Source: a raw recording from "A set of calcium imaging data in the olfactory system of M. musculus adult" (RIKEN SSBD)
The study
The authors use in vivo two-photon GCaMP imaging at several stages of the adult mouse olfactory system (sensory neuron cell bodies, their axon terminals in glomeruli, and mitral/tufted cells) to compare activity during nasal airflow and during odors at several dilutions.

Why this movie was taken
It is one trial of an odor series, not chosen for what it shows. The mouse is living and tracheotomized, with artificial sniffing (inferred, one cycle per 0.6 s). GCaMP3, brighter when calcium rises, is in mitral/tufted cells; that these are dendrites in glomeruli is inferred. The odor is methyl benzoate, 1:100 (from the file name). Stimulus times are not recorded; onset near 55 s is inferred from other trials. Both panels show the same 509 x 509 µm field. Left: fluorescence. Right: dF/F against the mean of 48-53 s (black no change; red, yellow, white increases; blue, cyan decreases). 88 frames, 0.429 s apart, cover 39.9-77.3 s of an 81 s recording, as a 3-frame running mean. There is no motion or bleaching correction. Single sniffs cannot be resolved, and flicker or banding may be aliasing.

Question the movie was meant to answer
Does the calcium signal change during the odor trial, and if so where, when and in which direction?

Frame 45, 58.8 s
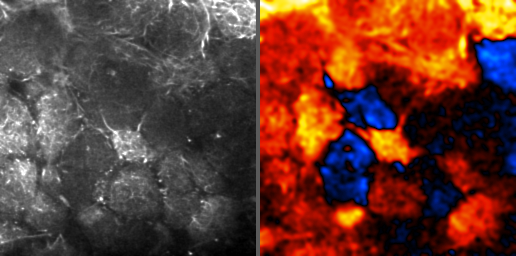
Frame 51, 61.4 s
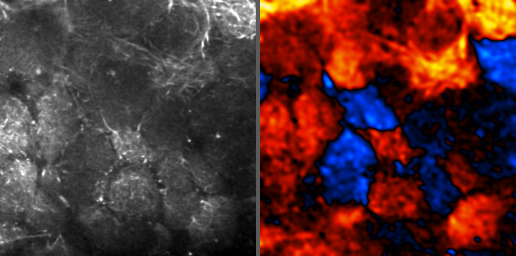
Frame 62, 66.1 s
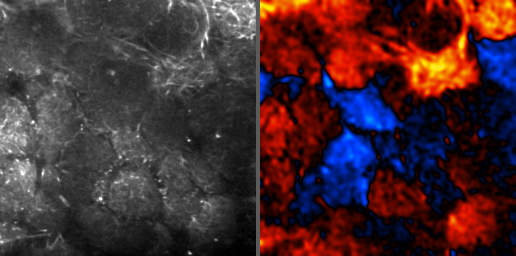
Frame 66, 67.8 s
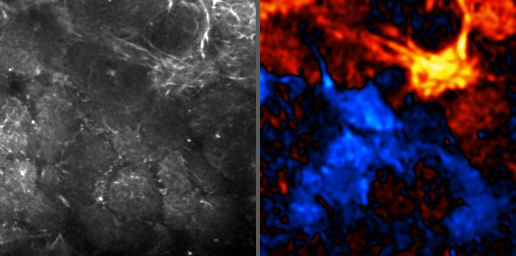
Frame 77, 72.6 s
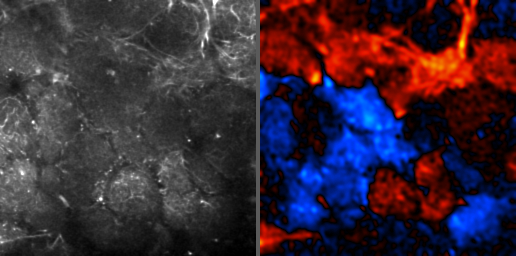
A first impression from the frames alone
Two neighbouring glomeruli are suppressed together but part ways: one rebounds above baseline, the other stays down. Both territories fall by 58.0 s and look alike for over 10 s. From about 73 s the large one recovers, overshoots and jumps to about 37% by 77.3 s, while its neighbour stays about 24-28% below baseline behind a sharp border. A shared cause such as focus, bleaching or general network state does not readily predict this divergence. Notes 13 and 14 report the same recovery in two other trials. Each glomerulus probably keeps its own after-effect of the odor; the cause of suppression and of rebound is not established.

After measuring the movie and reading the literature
Neighbouring silenced smell units recover at different times
In one mouse's smell centre, two neighbouring units fell quiet together during an odor, but about six seconds after its apparent end one climbed well above its starting level while the other stayed below its own, in all three repeats.

What cannot be tested comes first. The cause needs odor concentration, sensory input, other dilutions and a blank, and none is available. My one within-field test of a mechanism came out against it.

Mitral and tufted cells send dendrites into glomeruli, so each territory should report the output side of one odor channel (inferred). After an onset near 55 s, two adjoining territories flash and then fall below baseline. The larger peaks at +72%, sinks to about -31% and ends at +40%; the smaller peaks at +31%, sinks to about -36% and ends at -30%. The dF/F panel gives +33% and -22% at the end. Pre-odor SD is about 2%.

This pair diverges in 3 of 3 trials: in the others the larger ends at +34% and +36%, the smaller at -23% and -36%. Late-rise maps correlate 0.93-0.97, against at most 0.17 for shifted maps. All are one field, one odor, one dilution.

Could processing have made it? The 3-frame mean blurs timing by about a second but cannot separate neighbours. Normalizing to 48-53 s sets the baseline, not a divergence within the trial. Unsubtracted offset shrinks dF/F and cannot flip its sign. Drift is below one pixel. Single-plane imaging leaves a small focus risk, but the larger territory's baseline structure returns (0.90-0.94). The excerpt stops at 77.3 s, so whether the smaller one later rebounds is unknown.

Several measurements narrow the claim. The larger territory is probably two units that swap order between trials, plus a strip that does not recover. The smaller one climbs a little in trial 1. Their similarity while suppressed may be a fluorescence floor.

A field-wide fall at 67.0-68.3 s probably marks odor offset (inference); the rebound begins about 6 s later. I first favoured falling residual odor re-exciting a sensitive territory, because pixels with larger onset transients rebounded more. By territory this vanishes: over 11 territories below baseline after offset, rho is 0.03; only three rebound, two of them parts of the larger one, and the strongest onset responders do not. Depth does not predict it either (rho -0.15). Washout (30%), circuit rebound (35%) and sensory-neuron recovery (27%) are therefore not separated. Other territories suppressed during odor rise by 69-72 s, which resembles the OFF responses of PMC3578271.

Nearest opened paper: PMC11908152, with mixed excitation and suppression and weaker responses of sensitive glomeruli at high concentration. What I did not find in passages read is a repeatable delayed overshoot beside a still-suppressed neighbour. The source paper was not located, and its Figure S4 may plot these trials. Lower dilutions, sensory-terminal imaging and longer recordings would decide.

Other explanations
1. Circuit or intrinsic rebound after release from inhibition, about 35%. For: suppression comes first, with sharp glomerular borders; the territory at (62,234), suppressed with no onset peak, rises by 69-72 s, right after apparent offset. Against, for B: delayed about 6 s and still growing about 10 s after offset; S is as deeply suppressed and shows no overshoot; depth does not predict rebound over 11 territories (rho -0.15).
2. Recovery or after-discharge of the sensory neurons, after adaptation or receptor-level inhibition, without lingering odor, about 27%. For: PMC8059884 reports that suppressed M/T calcium usually goes with reduced glutamate input. Against: nothing measured; input was not imaged.
3. Motion, focus, bleaching or display, about 3%. Against: drift at most 0.75 px, opposite signs in adjacent areas, three matching trials, baseline structure restored in B.
4. Unrecorded valve or airflow event near 73 s, about 5%. For: timing is tight across trials. Against: no field-wide step at 73 s like those at 55 and 67 s.
Caution: both may simply have reached a low resting fluorescence. S falls to a similar gray value each trial (40.9, 41.2, 42.5) while its baseline rises from 61 to 70. Contrast may be scaled per movie, so this is a hint only. If true, the similarity says nothing about a shared cause.

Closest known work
Nearest: PMC11908152 (opened at passages). M/T glomeruli, two-photon. Same: excitation and suppression in one field, and sensitive glomeruli responding less at high concentration. Differs: awake mice; passages read do not describe delayed post-odor rebound. Left as new: one territory's delayed, repeatable overshoot beside a neighbour still below baseline, in one field.
PMC3578271 (opened at passages): juxtaglomerular neurons with OFF and inhibited responses; OFF latency tracked odor duration. Same: calcium rise linked to odor ending, and so close to the territories that rise right after offset here. Differs: transient single-cell responses, 2 s pulses, not a whole M/T territory.
PMC8059884 (opened at passages): suppressed M/T calcium usually goes with reduced glutamate; some glutamate rises outlast odor. Differs: no neighbour divergence or delayed rebound in passages read.
PMC6397952 (opened at passages): M/T cells signalling falls in concentration. Differs: spikes, single-sniff time scale.
PMC3610170 (opened at passages): M/T glomeruli; apparent offset responses when awake mice sniff in bursts. Differs: sniffing is artificial here (inferred).
PMC13116878 (opened at passages): glomerulus-specific basal activity, which permits decreases.
PMC7335155 (opened at passages): sensory-neuron antagonism; nothing on rebound in passages read.
PMC4585128 (abstract opening only): output habituation, with a peripheral cause in its title.
Patterson et al. 2013 (odor afterimage in M/T cells) is recalled, not read; PMC8059884 cites a Patterson et al. 2013, and the title search did not find it.

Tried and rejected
Drift, duplicate frames and saturation and focus do not explain it. Decoding the dF/F panel gave the same divergence. Stable puncta were too noisy as fiducials: one varied 119-149 within a trial. Random recovery times were rejected for B as a whole (75.6 s three times), but its lower-left part crosses at 74.3, 75.1 and 75.6 s. A global event at 73 s was not seen. Pixel-level correlation of onset size with rebound failed at territory level (n = 11, rho 0.03), so washout was lowered from 45% to 30%; among the five components suppressed during odor rho was 0.7, p 0.19, too few to use. A last search on mitral rebound discharge was refused because none were left.

